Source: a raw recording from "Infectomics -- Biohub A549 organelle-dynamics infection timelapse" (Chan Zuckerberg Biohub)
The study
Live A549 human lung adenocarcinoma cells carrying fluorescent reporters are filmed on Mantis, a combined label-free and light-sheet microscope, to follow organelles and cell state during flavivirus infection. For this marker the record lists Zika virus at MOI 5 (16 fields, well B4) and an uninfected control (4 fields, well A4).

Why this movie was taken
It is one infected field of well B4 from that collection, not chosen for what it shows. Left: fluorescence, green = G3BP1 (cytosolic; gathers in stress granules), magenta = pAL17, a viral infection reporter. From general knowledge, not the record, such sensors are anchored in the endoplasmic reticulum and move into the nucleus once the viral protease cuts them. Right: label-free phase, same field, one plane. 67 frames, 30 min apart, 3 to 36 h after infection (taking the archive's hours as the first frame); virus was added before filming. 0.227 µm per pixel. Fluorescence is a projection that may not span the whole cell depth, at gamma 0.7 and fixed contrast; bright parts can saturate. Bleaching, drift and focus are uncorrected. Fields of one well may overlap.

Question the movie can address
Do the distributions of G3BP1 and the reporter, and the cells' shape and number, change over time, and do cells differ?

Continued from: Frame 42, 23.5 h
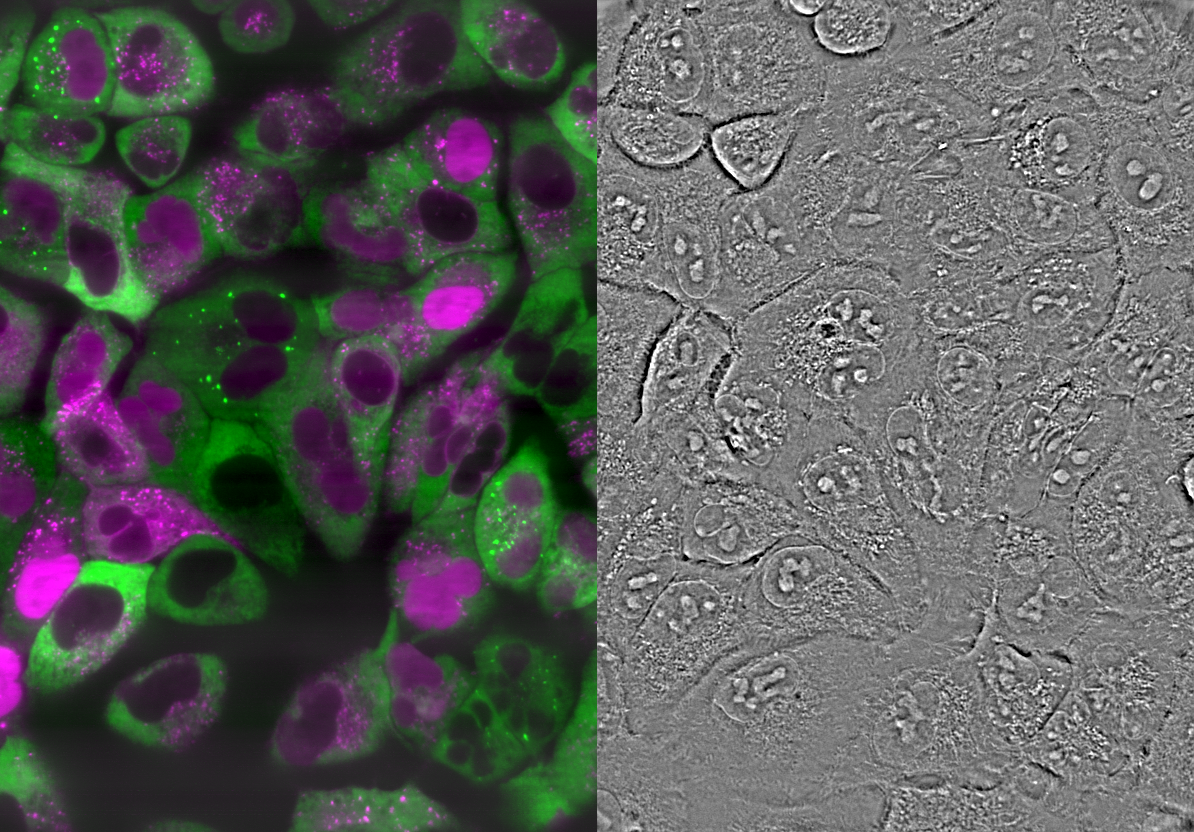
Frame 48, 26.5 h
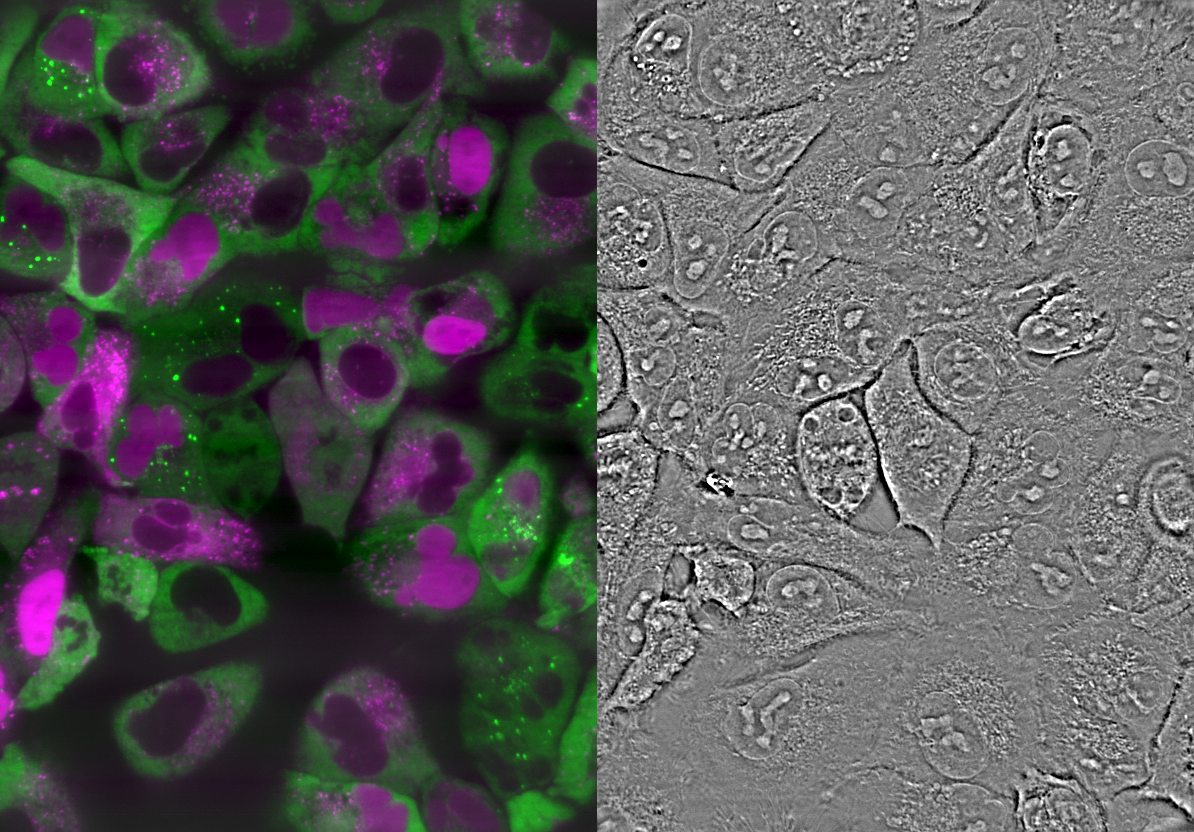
Cells still enter mitosis late in the movie, even one carrying reporter in its nucleus. The G3BP1-rich cell at lower left loses its nuclear boundary by 25.5 h and is two separated bodies with dark chromatin masses by 26.5 h. Beneath the binucleate cell, another loses its nucleus by 25.5 h and fills with round dark vacuoles. It shows no daughters an hour later, so either slow mitosis or damage is possible. Its right-hand neighbour keeps reporter in its nuclear lobes until 26.0 h; by 26.5 h reporter and G3BP1 mix around darker, chromosome-like patches. This fits envelope breakdown releasing soluble nuclear reporter.

Granules persist in the binucleate cell and the upper-left cell, and from 24.5 h they again dot the cell with the three-lobed nucleus. The last two have reporter-filled nuclei, so stress and protease activity coexist in them. The two brightest reporter-filled nuclei on the right lie in cells that narrow and gain thick phase edges from about 25.5 h, perhaps early virus-induced injury, though crowding or migration could do this too.

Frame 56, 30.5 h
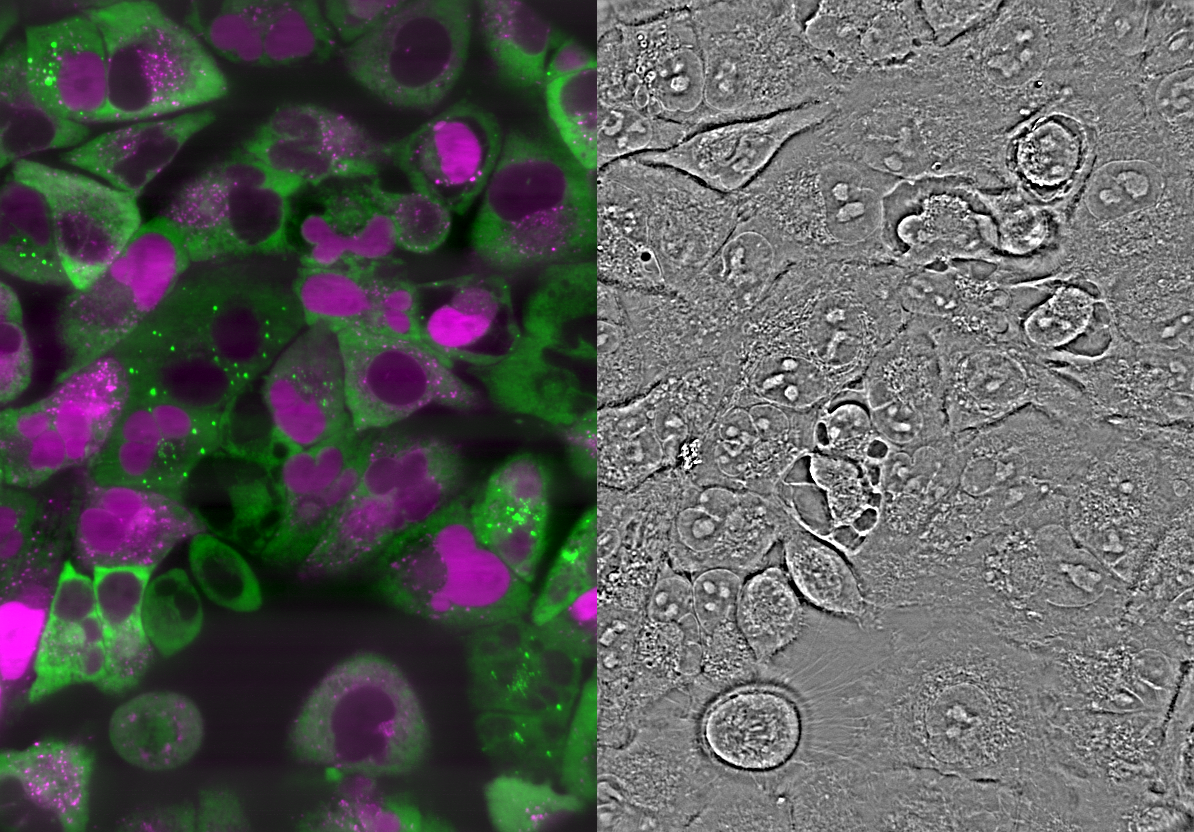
Viral protease activity now seems to reach more cells, and some cells become badly damaged. The reporter-rich spindle below the binucleate cell has dark nuclear lobes until 28.0 h, then fills them with reporter by 30.0 h while G3BP1 stays out, as expected for cleavage and import.

The dividing cell that had released nuclear reporter is a rounded metaphase by 27.0 h. Its two daughters have reporter-filled nuclei by 28.0 h, supporting rapid re-import of soluble, cleaved reporter. Its vacuolated neighbour also yields two bodies by 28.0 h, so it was in mitosis as well as swelling. The vacuoles then enlarge and squeeze G3BP1 into rims. In other cells Zika swells ER into vacuoles (PMC6971992); that is possible here.

Cavities also open beside reporter-filled nuclei on the right. A small cell there becomes a smooth sphere without a nucleus by 28.5 h, shows a dark centre at 29.0 h, and has a second round body beside it, out of focus, at 29.5 h; mitosis is more likely than death. Elsewhere, a G3BP1-rich cell divides by 30.0 h and another rounds, leaving retraction fibres. The binucleate cell keeps its granules.

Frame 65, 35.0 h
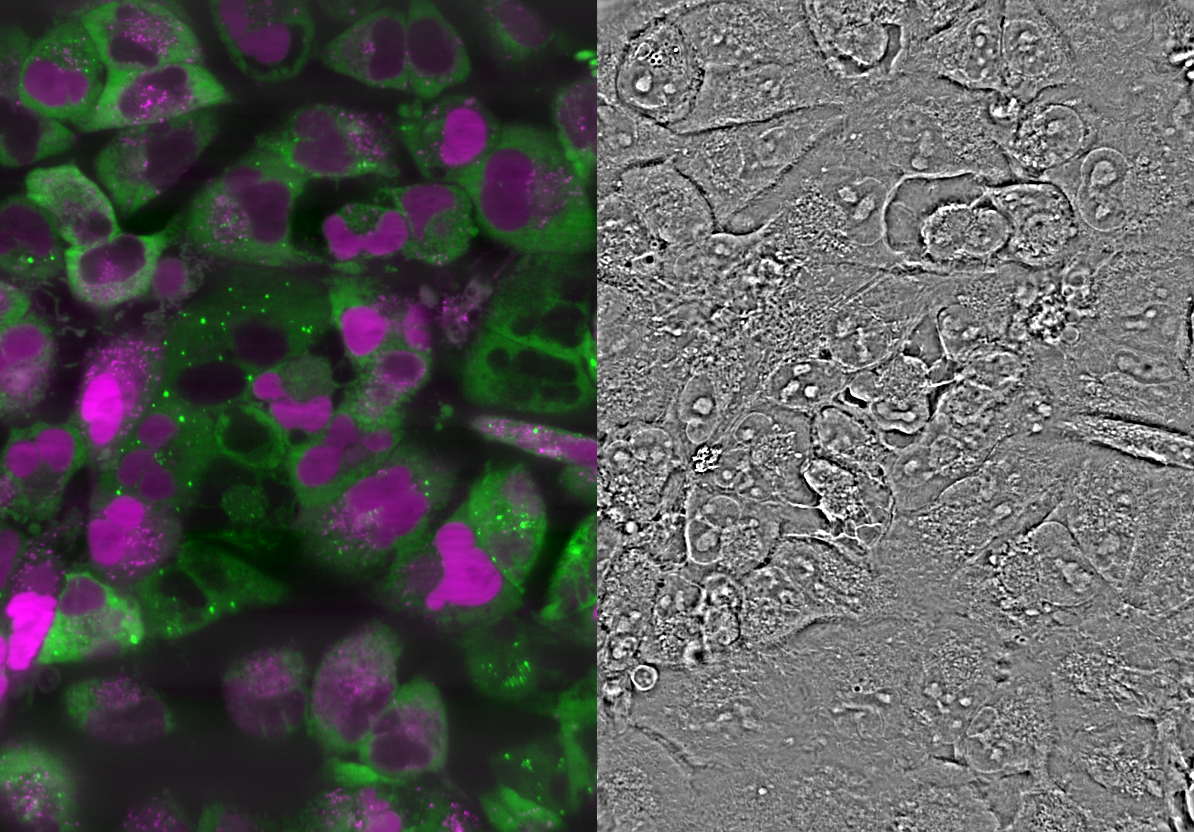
Death now visibly removes some reporter-positive cells, while division continues around them. On the right, the cell with a cavity beside its bright nucleus shrinks inside a widening halo by 32.0 h and is a cluster of blebs and fragments by 33.0 h. The cell to the upper left of the binucleate cell keeps its reporter-filled nucleus until 33.5 h, collapses by 34.0 h and leaves a small remnant by 35.0 h. One of the two G3BP1-rich daughters at lower left blebs at 34.0 h and is lost by 35.0 h. Blebbing fragmentation fits apoptosis, probably virus-induced, although no death marker confirms it.

A brief stress response accompanies protease activity on the right. The large cell with a round nucleus is smooth at 31.0 h, fills with G3BP1 granules at 31.5–32.0 h and has lost nearly all of them by 33.0 h, while nuclear reporter climbs from about 1.5 to 2.5 times its cytoplasm by 35.0 h. Granules can thus come and go within about an hour. The reporter-rich cell left of the binucleate cell also fills its nucleus by about 31.5 h.

Positive nuclei do not all lead to prompt death: the bright cell above flattens again. The upper-left cell's granules shrink after 31.5 h but some remain, beside vesicles present since about 25 h. The binucleate cell keeps granules and dark nuclei. Several mostly reporter-dark cells round and divide, including the large lower cell by 33.0 h.

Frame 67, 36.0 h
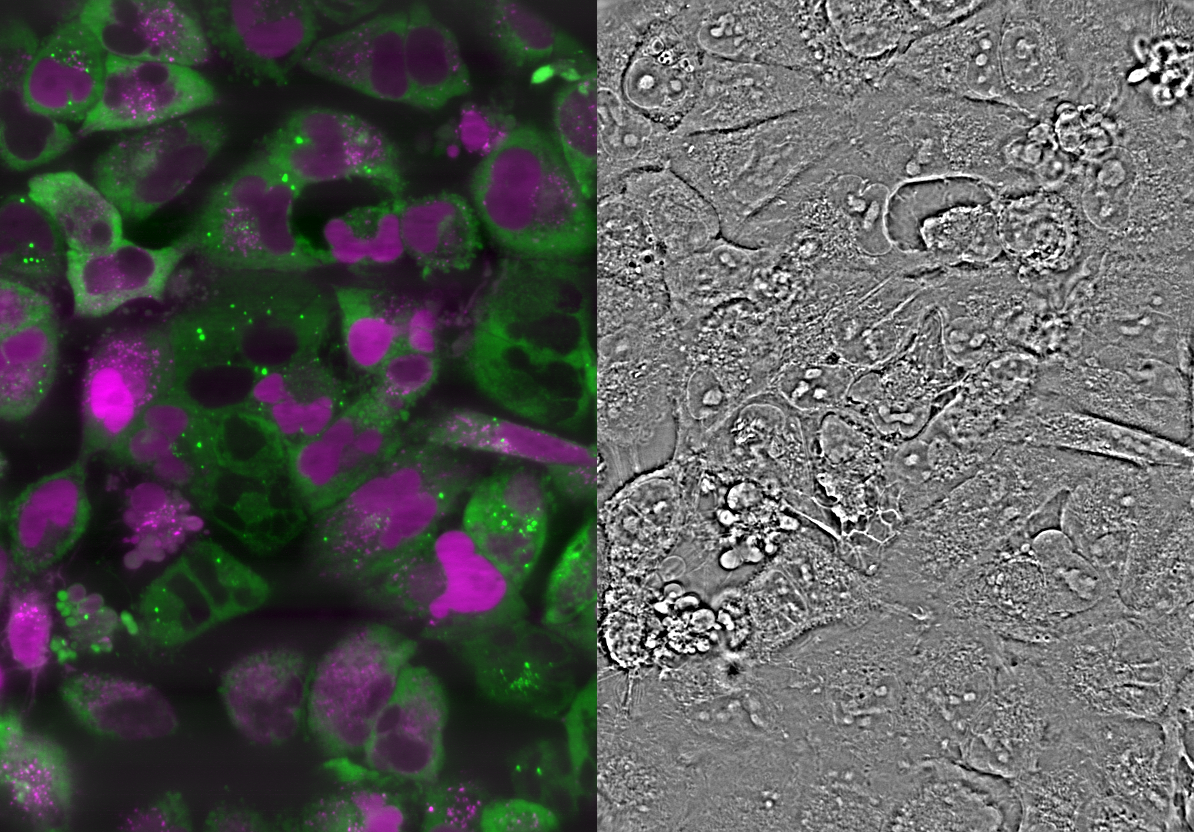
Death now spreads among reporter-positive cells, with at least three collapsing within the hour. The cell below the bright reporter-filled spindle has an intact two-lobed nucleus at 35.0 h and is a blebbing mass by 35.5 h, its reporter now in the blebs too, which suggests that its nuclear boundary has failed. The reporter-positive cell at upper right that had just flattened blebs around a still-round nucleus at 35.5 h and fragments by 36.0 h. The remaining G3BP1-rich daughter at lower left, with a moderately positive nucleus, draws in and then breaks into blebs, some packed with G3BP1; these are cell fragments, not stress granules. Beside it, the long-standing left-edge nucleus, among the brightest of all, dims and shrinks as its cell pulls in on thin fibres, probably the start of another collapse. Such fast blebbing fits apoptosis driven by caspases and actomyosin, probably virus-induced.

Reporter level does not set the timing alone: the very bright nucleus at lower right stays intact, and another left-edge cell contracts but re-tapers. The binucleate cell ends with granules and dark nuclei, and the vacuolated cells remain whole. Infection outcomes therefore stay uneven to the end.

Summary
Zika translates and replicates at the ER, where its protease should free the reporter to enter nuclei. Infected cells may also stall translation, gathering G3BP1 into stress granules. From 3 to 13 h these A549 cells mainly crawled, spread and divided, with diffuse G3BP1 and mostly reporter-dark nuclei. Convincing nuclear reporter appeared in at least four cells at 14–15 h, on both sides of the field, and reached many more later. A few granules formed in a left-edge cell by 15.5 h and many more from 17 h, notably in the central cell with two nuclei, where they waxed, waned and persisted to 36 h. Other granule-bearing cells gained nuclear reporter at about the same time. Divisions continued, some in reporter-positive cells. Vacuoles enlarged in a few cells from about 25 h. Several reporter-positive cells blebbed and fragmented from 33 h, consistent with virus-induced apoptosis, while others remained intact.

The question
Yes, both distributions and cell shape changed, and cells differed strongly. By an approximate automated measure, nuclei holding over 1.3 times the reporter of their nearby cytoplasm rose from none at 3–10 h to about 13% at 15–18 h, 40% at 23–26 h and 50% at 31–34 h. In three uninfected fields they stayed rare, a few per cent at most. High-contrast G3BP1 spots rose about fivefold after 16.5 h here but not in those fields. In the control frames sampled, cells also had lobed nuclei and divided, but did not form large vacuoles. Infection is therefore the likely cause, and lobed nuclei are not a sign of it. A second infected field, which may overlap this one, showed both rises too. No viral staining proves infection cell by cell, and dark nuclei with little reporter do not exclude it. Division and spreading crowd the field by 23.5 h and fragmentation follows, but net number is uncertain because cells cross the borders and I made no full count.

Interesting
1. A reporter-positive cell divided, mixing reporter with cytoplasm at 26.5 h and showing it in both daughter nuclei by 28 h. Protease activity need not block mitosis, and reporter inheritance could inflate counts of new infections. I am fairly confident. Lineage tracking with a chromatin marker and viral RNA staining would test this.

2. Granules often arose while nuclear reporter was rising: in the upper-left cell at 17 h, and as a burst of under about 1.5 h in a large right-hand cell at 31.5–32 h. The brightest nuclei lacked obvious granules, and the central binucleate cell had too little reporter to judge. Granules may mark a stage when viral RNA is sensed but suppression is incomplete; Zika is known to limit granule formation (PMC6613768). Confidence is moderate for the timing and low for the cause. PKR knockout, phospho-eIF2α and viral RNA staining with single-cell timing could test it.

3. Large vacuoles compressed G3BP1 into thin partitions in reporter-poor cells that stayed whole at 36 h. This may be ER swelling, as described for Zika elsewhere (PMC6971992), a route of injury distinct from blebbing. Vacuolation is clear, but its origin is uncertain. SEC61B and lysosomal markers, electron microscopy and a protease inhibitor could test it.

